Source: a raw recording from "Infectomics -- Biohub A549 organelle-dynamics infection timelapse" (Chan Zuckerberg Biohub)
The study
Live A549 human lung adenocarcinoma cells carrying fluorescent reporters were imaged in 3D over time on Mantis, a combined label-free and light-sheet microscope, under three conditions: uninfected, dengue virus (MOI 5) and Zika virus (MOI 5), with 81 fields each.

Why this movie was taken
It is one of the Zika virus fields (well B4) of a systematic collection, not chosen for what it shows; it may be uneventful. Left: fluorescence, green = CAAX-mScarlet (plasma membrane), magenta = H2B-IFP (nucleus). Right: label-free phase of the same field, one plane. No channel reports which cells are infected. 11 frames, 120 min apart, 5 h to 25 h after infection (taking the archive's 'hours post perturbation' as the first frame); 0.260 µm per pixel. Fluorescence is a projection that may not span the cells' whole depth, reduced in size, gamma 0.7; the brightest parts can saturate. Contrast is fixed; bleaching, drift and focus are uncorrected. Events shorter than 2 h can be missed. Fields of one well can overlap, so they are not independent replicates.

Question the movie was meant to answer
What, if anything, changes in the shape, membrane, nuclei, number and position of A549 cells between 5 h and 25 h after Zika virus was added?

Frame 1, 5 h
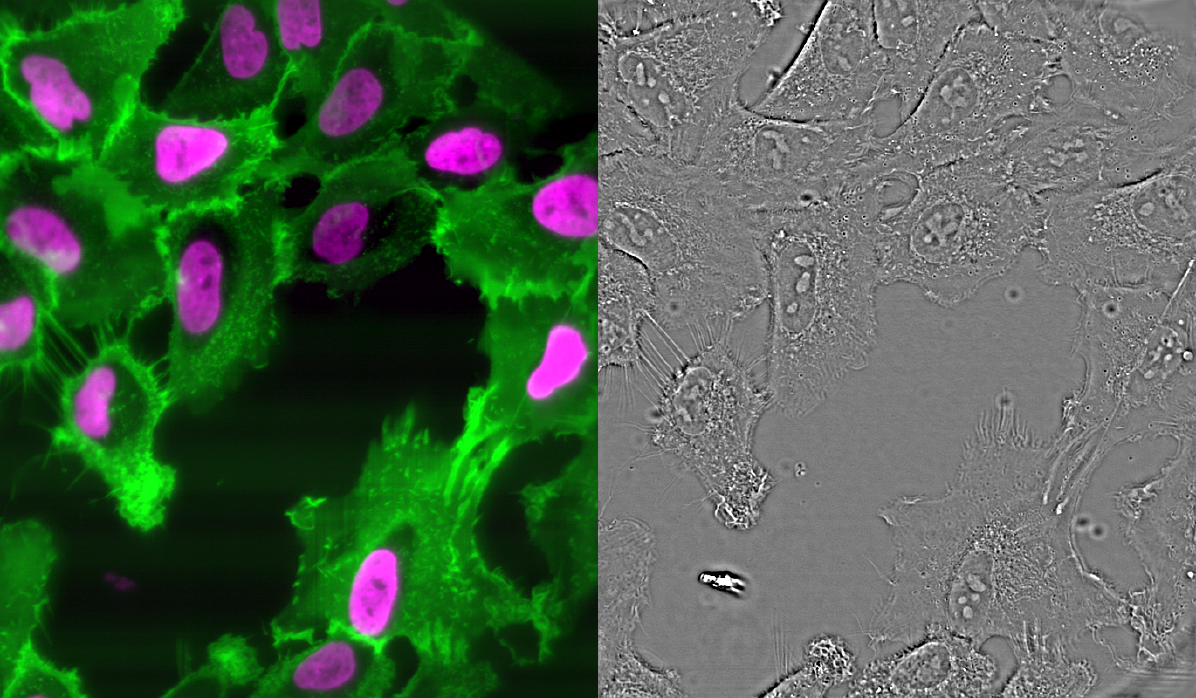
These are A549 cells, a motile lung adenocarcinoma line that spreads flat, forms loose epithelial contacts and divides roughly daily in culture. CAAX-mScarlet is anchored by its lipid tail to the inner face of the plasma membrane, so it reports cell edges, protrusions and folds; H2B-IFP reports chromatin. From other work, Zika virus enters by endocytosis and copies its RNA on remodelled ER, with new virions usually appearing from about half a day onward. The movie asks whether that hidden cycle eventually alters cell shape, nuclei, survival or movement, although no marker shows which cells are infected.

At 5 h the cells look healthy and adherent. They form a patchy sheet around open substrate, with CAAX concentrated where neighbours meet or overlap. All clearly visible nuclei are in interphase: smooth ovals or slightly indented, with H2B-poor gaps that match the prominent nucleoli in phase. One highly refractile fragment with faint H2B lies on the bare substrate, probably debris from a cell that died earlier, so some death precedes any likely viral killing.

Cells bordering the gap extend ragged lamellae and finger-like protrusions. One cell on the left remains tied to neighbours by thin fibres, probably retraction fibres or filopodia, while its opposite end bears a crumpled, CAAX-rich mass, probably ruffles or blebs. Uninfected A549 cells do this too, so nothing here can be assigned to Zika.

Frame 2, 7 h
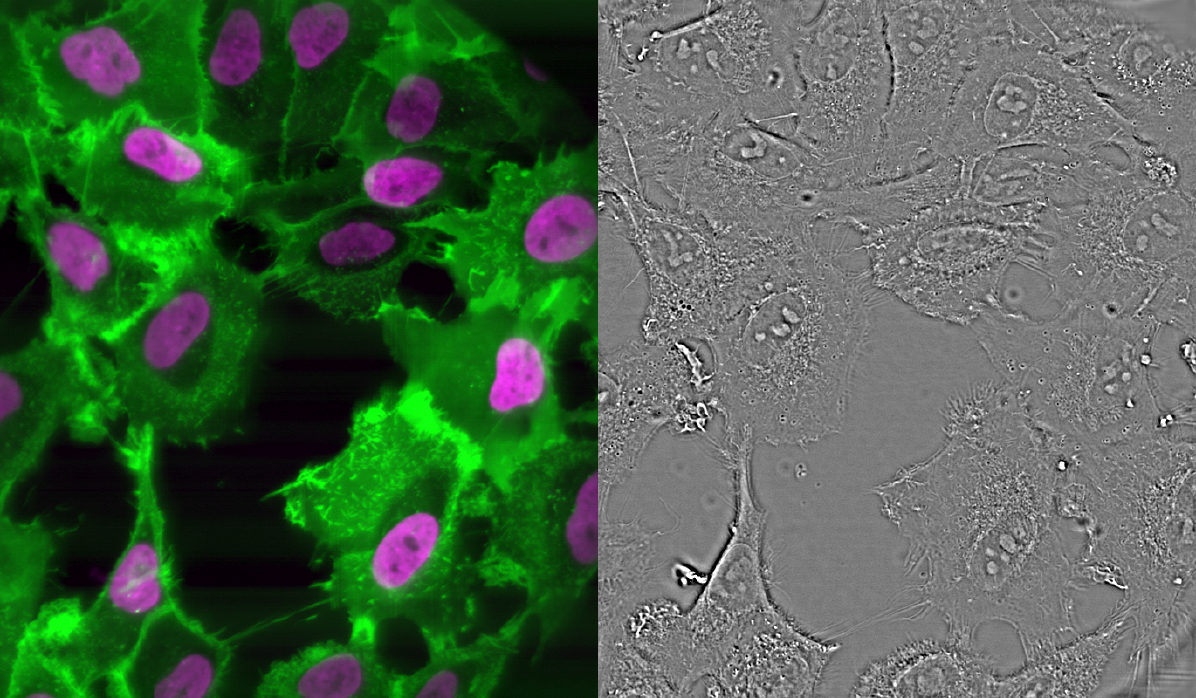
The sheet is rearranging by active crawling. Cells move in different directions and by different distances, which a shift of the stage could not produce. The fibre-tethered cell on the left has most likely moved about 45 µm across the gap. A spindle cell now lies where its CAAX-rich end pointed, trailing a long tail back to its former neighbours. That makes the crumpled mass probably a ruffling front rather than blebs, and the fibres a retracting rear, with actin pushing ahead while myosin pulls against adhesions slow to let go. A 2 h interval leaves this identity probable, not certain.

On the opposite margin, the large cell has lost its finger-like fringe, its surface is more CAAX-rich and folded, and its neighbour has spread a smooth lamella into the gap. Their bright border probably reflects overlap or piled-up membrane.

Visible nuclei remain in interphase, and extra ones near the field edges can be explained by migration. Motile A549 cells do this uninfected, so no Zika effect is evident.

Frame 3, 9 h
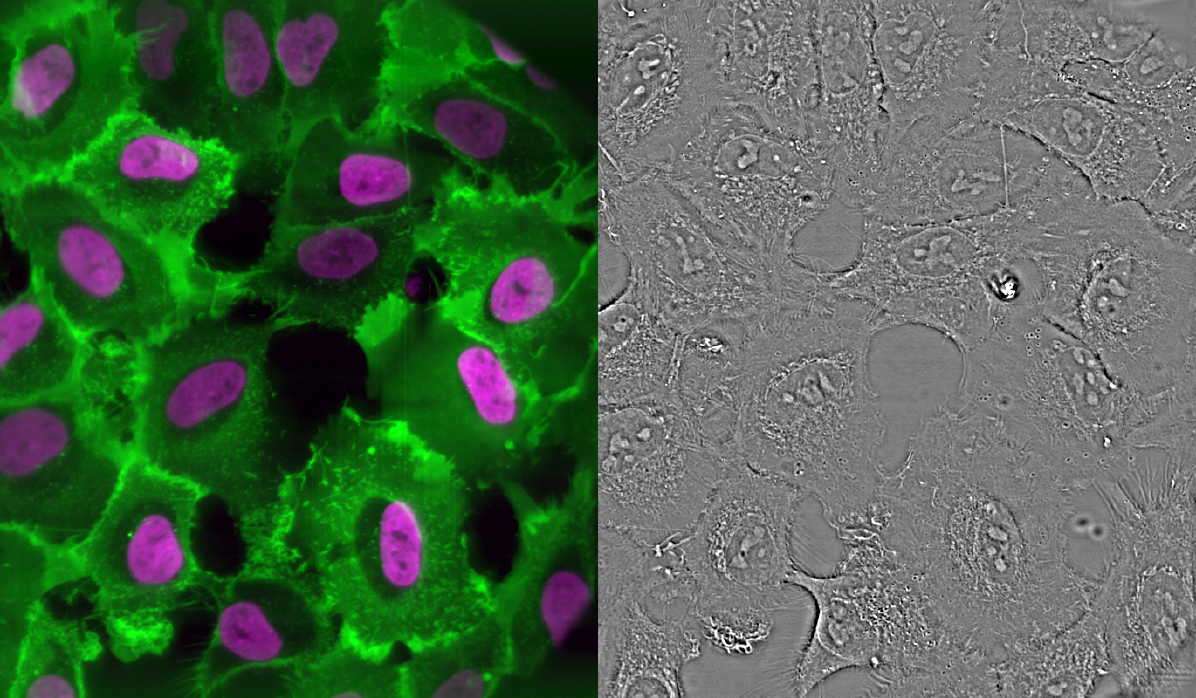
The cells bordering the gap have spread into it, cutting one broad opening into several smaller holes. The large cell has flattened and widened, its CAAX-rich folds now sparser and its front less bright, as if stored surface membrane had been paid out into lamellae while actin pushed its edge forward. The cell opposite has advanced too, its nucleus shifting and turning with it. The remaining holes have smooth, concave rims, which suggests contractile actin arcs strung between adhesions, though actin is unlabelled.

The spindle cell has probably lost its tail and spread into the broader cell near the same place, as expected once a slow rear finally lets go.

A compact, highly refractile body with weak H2B signal and little CAAX now sits in a small hole among healthy cells. It is probably chromatin-containing debris from a dead cell that settled there, since no neighbour is seen dying. The intact nuclei remain in interphase, so neither the spreading nor this single remnant can be attributed to Zika.

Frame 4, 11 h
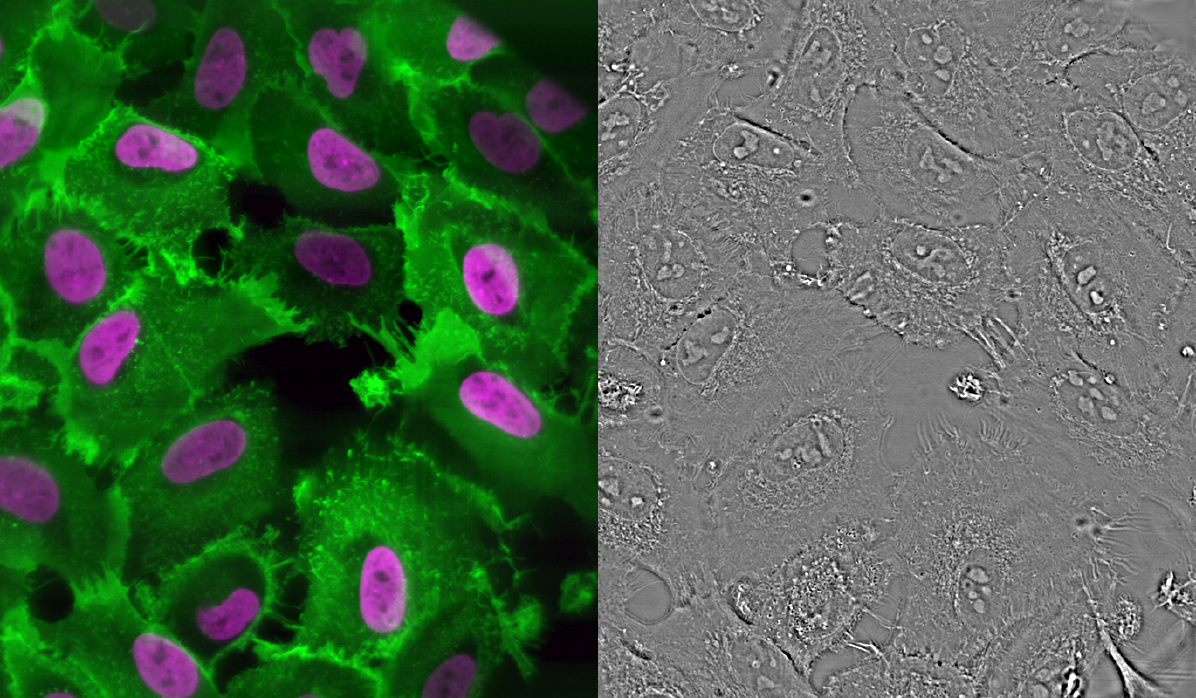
The sheet is pulling apart around the central gap as much as filling it. Cells below the gap have moved 13–15 µm away while those above stayed nearly in place, so this is divergent crawling rather than drift. A cell, probably from the left margin, has wedged in with a broad, CAAX-smooth lamella. The right-hand cell's advancing front has narrowed, and straight fibres now span to its neighbour, as expected when an edge withdraws while adhesions still hold.

A refractile, crumpled body at that front is CAAX-rich and has no evident H2B. It could be a ruffle or a membrane fragment, and is not clearly the chromatin-bearing debris of 9 h, which has left its hole.

Below, one organelle-rich cell's nucleus has become kidney-shaped, curving around a CAAX-poor zone. In other work, Zika gathers ER-derived replication sites beside the nucleus, but in HeLa cells these rise mainly from about 16 h (PMC10754076), and uninfected A549 nuclei in this experiment are often notched too. Crowding or a migrating cell's cytoskeleton is therefore at least as likely. No mitosis or fragmenting nucleus is visible.

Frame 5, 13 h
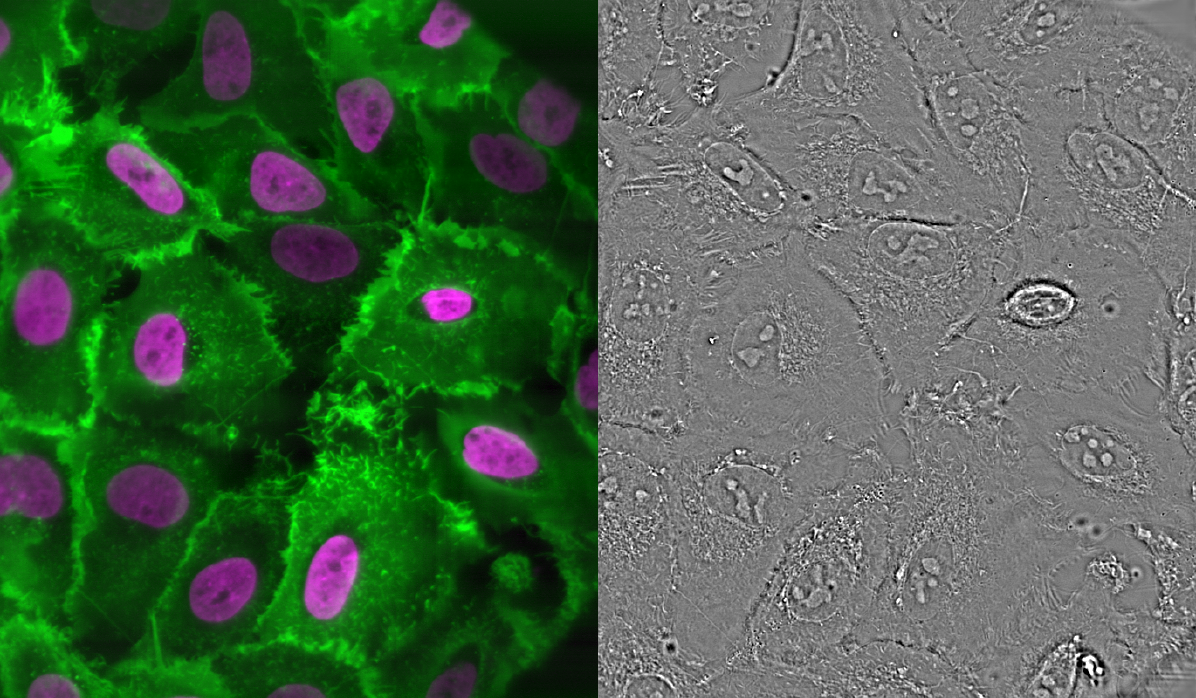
The cells have largely closed the central gap. The left-hand cell's nucleus and finger-fringed front have moved inward together, showing whole-cell migration, while the upper of the two right-hand cells has spread a broad apron toward it and the cell below has pushed up. The crumpled CAAX-rich body has given way to a tangle of membrane threads where these fronts meet, which favours ruffles or retraction fibres over debris.

That upper right-hand cell has also changed inside. Its nucleus has less than half its former projected area, with locally brighter H2B, a sharply refractile rim and a CAAX-poor halo. Its total projected H2B has fallen by about half as well, which chromatin compaction alone would not produce, so the nucleus has more probably rounded up and stands taller or tilted, partly outside what the projection captures. The cell remains well spread, with no blebs or nuclear fragments, so this is not evidence of death. Prophase seems unlikely, since no chromosomes are resolved. Infection is one possible cause, not a demonstrated one.

The kidney-shaped nucleus is now a smooth oval, so its indentation was reversible, weakening the case for a persistent viral replication site there.

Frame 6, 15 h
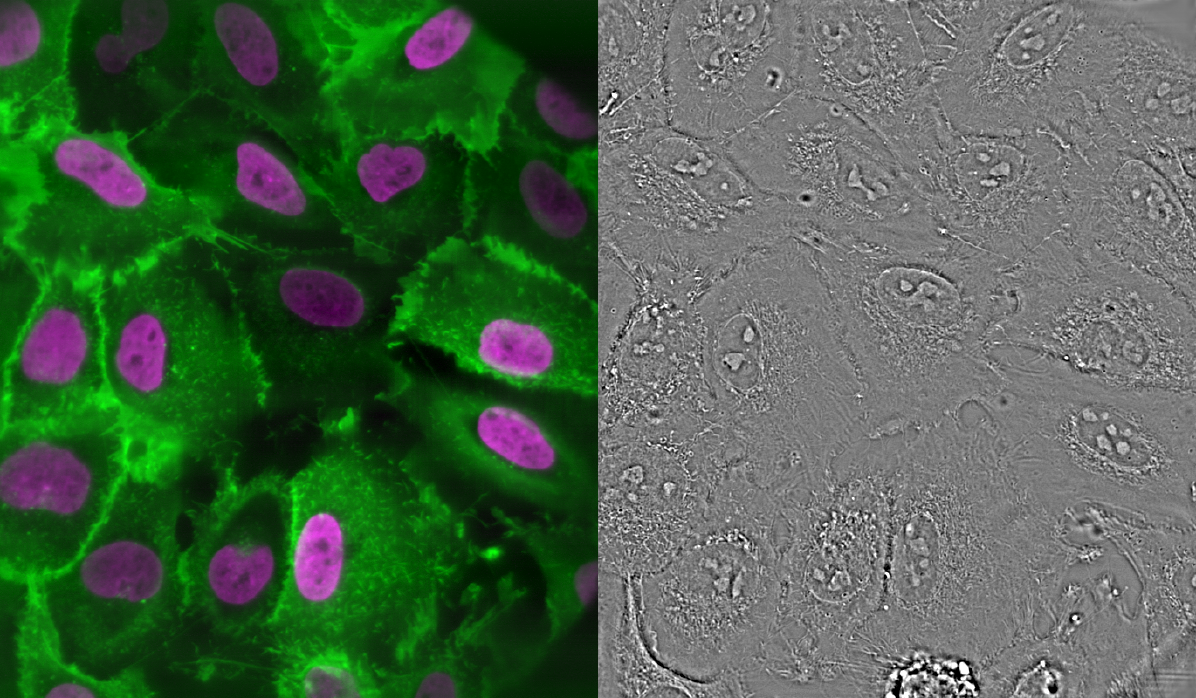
The upper right-hand cell's nucleus has flattened out again, so its change was a reversible one in shape or orientation, not a step toward death. Assuming it is the same cell, its nuclear area and most of its H2B signal have returned and the refractile rim is gone. Transient squeezing, tilting or rounding fits. The cell has also backed away from the gap, its nucleus shifting about 20 µm and a slit opening beside its lower neighbour. The tangled membrane threads have shrunk to a CAAX-rich stub, as expected of ruffles or retraction fibres, while the dim-nucleus cell has shifted into the vacated area.

The organelle-rich cell's nucleus is notched again around a CAAX-positive patch, and another nucleus above has become heart-shaped. A recurring notch could reflect a perinuclear organelle cluster, viral or not, or cytoskeletal forces.

At the bottom edge, a cell has rounded into a bubbly, highly refractile mass with radiating fibres. Blebbing death is plausible, but mitotic rounding cannot be excluded because the field cuts it off.

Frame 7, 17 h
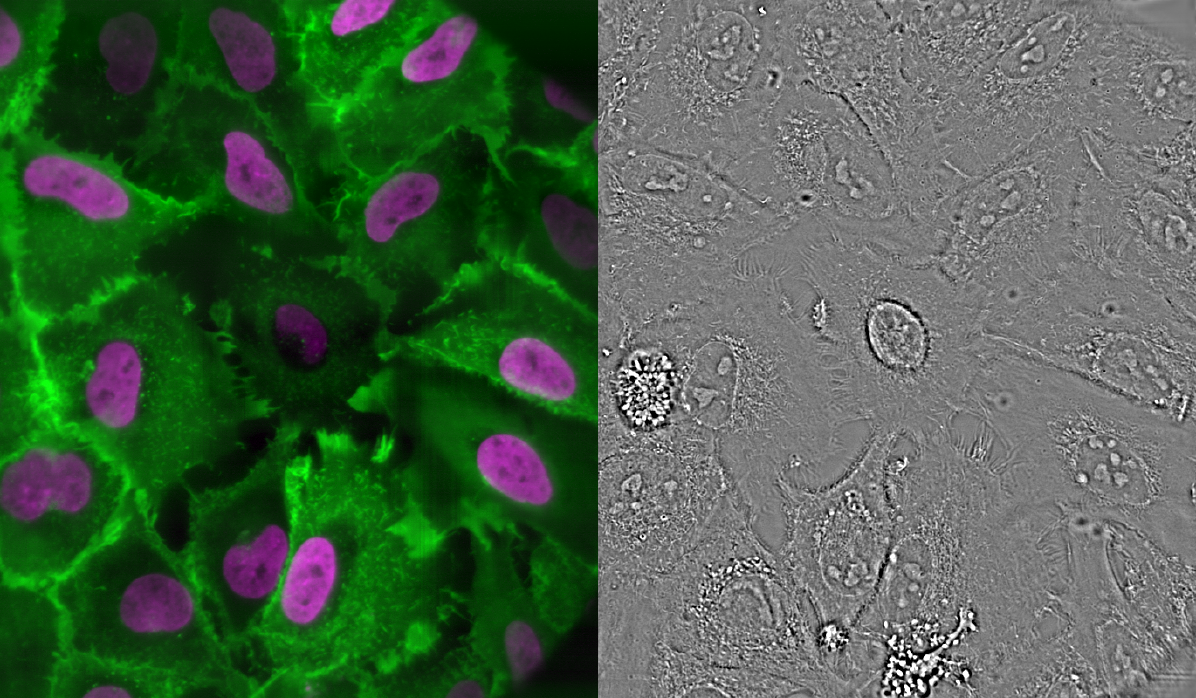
Cell death now looks more likely at the bottom edge. The bubbly mass there has broken into an irregular chain of refractile beads with a smaller cluster nearby, as apoptotic bodies would, which weakens mitotic rounding.

A cell on the left has probably rounded up too. Its nucleus is missing beside the cell it bordered, and a granular, refractile sphere with no clear H2B sits there. The projection may miss a raised nucleus, and the cell could instead have crawled out of the field, leaving the sphere as settled debris.

The dim-nucleus cell in the central gap stays spread, but its nucleus has changed form. Phase shows a sharp-rimmed oval nearly as large as the nucleus before, yet H2B fills only about half of it and its total signal has fallen by nearly two-thirds. The nucleus therefore has probably not shrunk to half; it more likely bulges or tilts so that part lies outside the projection, though a vacuole against it remains possible. A spread cell in an uninfected field of this experiment shows the same rim and partly missing H2B for several hours and then recovers, so this needs neither Zika nor death. The deaths fit Zika's later cycle, but also crowding, culture stress or imaging damage.

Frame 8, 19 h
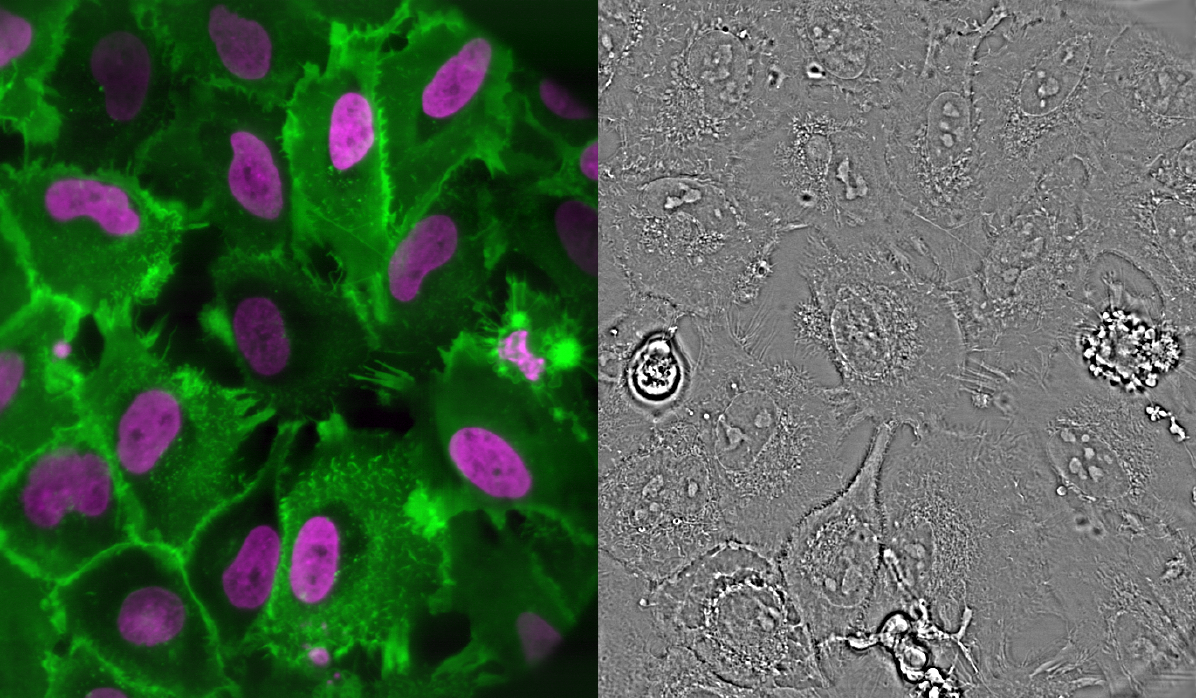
The right-hand cell beside the gap has most likely entered apoptosis. At 17 h it was spread with a smooth oval nucleus; near that place there is now a refractile, bubbly mass with CAAX-rich membrane around a small, irregular clump of H2B, and a few beads trailing from it. Rounding for mitosis is less likely, because the whole surface is blistered and no chromosome plate is resolved. In apoptosis generally, caspases drive actomyosin blebbing and chromatin collapse. Followed by position, this is probably the cell whose nucleus rounded up and recovered at 13–15 h, though the flat, normal nucleus between makes a direct link uncertain.

The two earlier remnants now each show a compact H2B spot, strengthening the case that they came from dead cells. By contrast, the dim-nucleus cell's H2B again fills a large, even oval, so its chromatin was not lost at 17 h.

Survivors still crawl; a cell from the upper edge has probably moved about 30 µm down among its neighbours. Three deaths within a few hours, at separate places in the sheet, fit Zika-induced killing, but without an infection marker light damage or culture stress remains possible.

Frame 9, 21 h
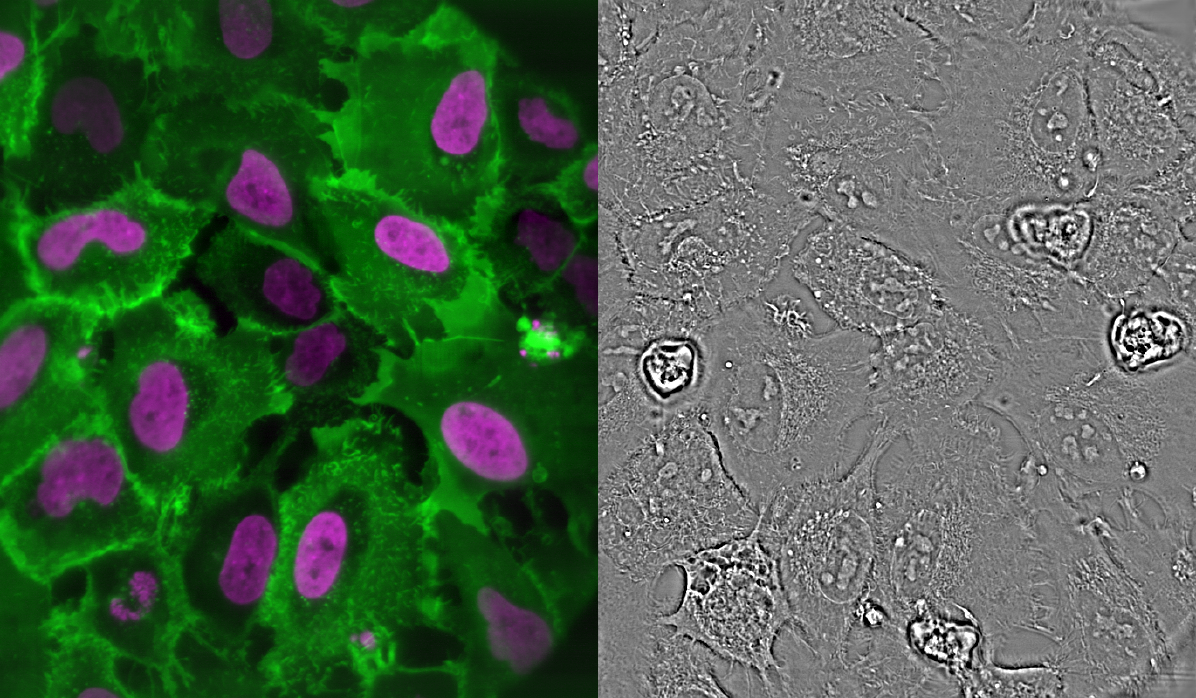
The dim-nucleus cell has probably divided. Its single large oval nucleus has been replaced by two smaller, similarly H2B-dim nuclei side by side, with a CAAX-rich border between two organelle-rich cells. Mitosis usually takes about an hour, so the rounded stages could fall between frames. Each nucleus carries about two-thirds of the former H2B signal rather than half, so a matching migrant remains possible. If it divided, the nuclear change at 17 h did not prevent cycling.

The lower-left cell is probably in mitosis. Its round nucleus, capped by refractile granules at 17–19 h, has resolved into condensed H2B clumps arranged in a partial ring around a clear centre, as in prometaphase, and its body has drawn in with spiky attachments. An uninfected cell in a parallel field takes a similar angular, bead-edged form around condensed chromatin, with interphase nuclei there 2 h later. Its spongy, vacuole-rich cytoplasm is less ordinary: in other cells Zika can cause death with ER-derived vacuoles (PMC6971992), so a stressed or failing mitosis, or early death, cannot be excluded.

The apoptotic right-hand cell has rounded up, its H2B now scattered beads, and another refractile mass without H2B has appeared near it, so remnants are accumulating. The upper-left nucleus bends more deeply around a granular cytoplasmic zone, possibly an organelle cluster.

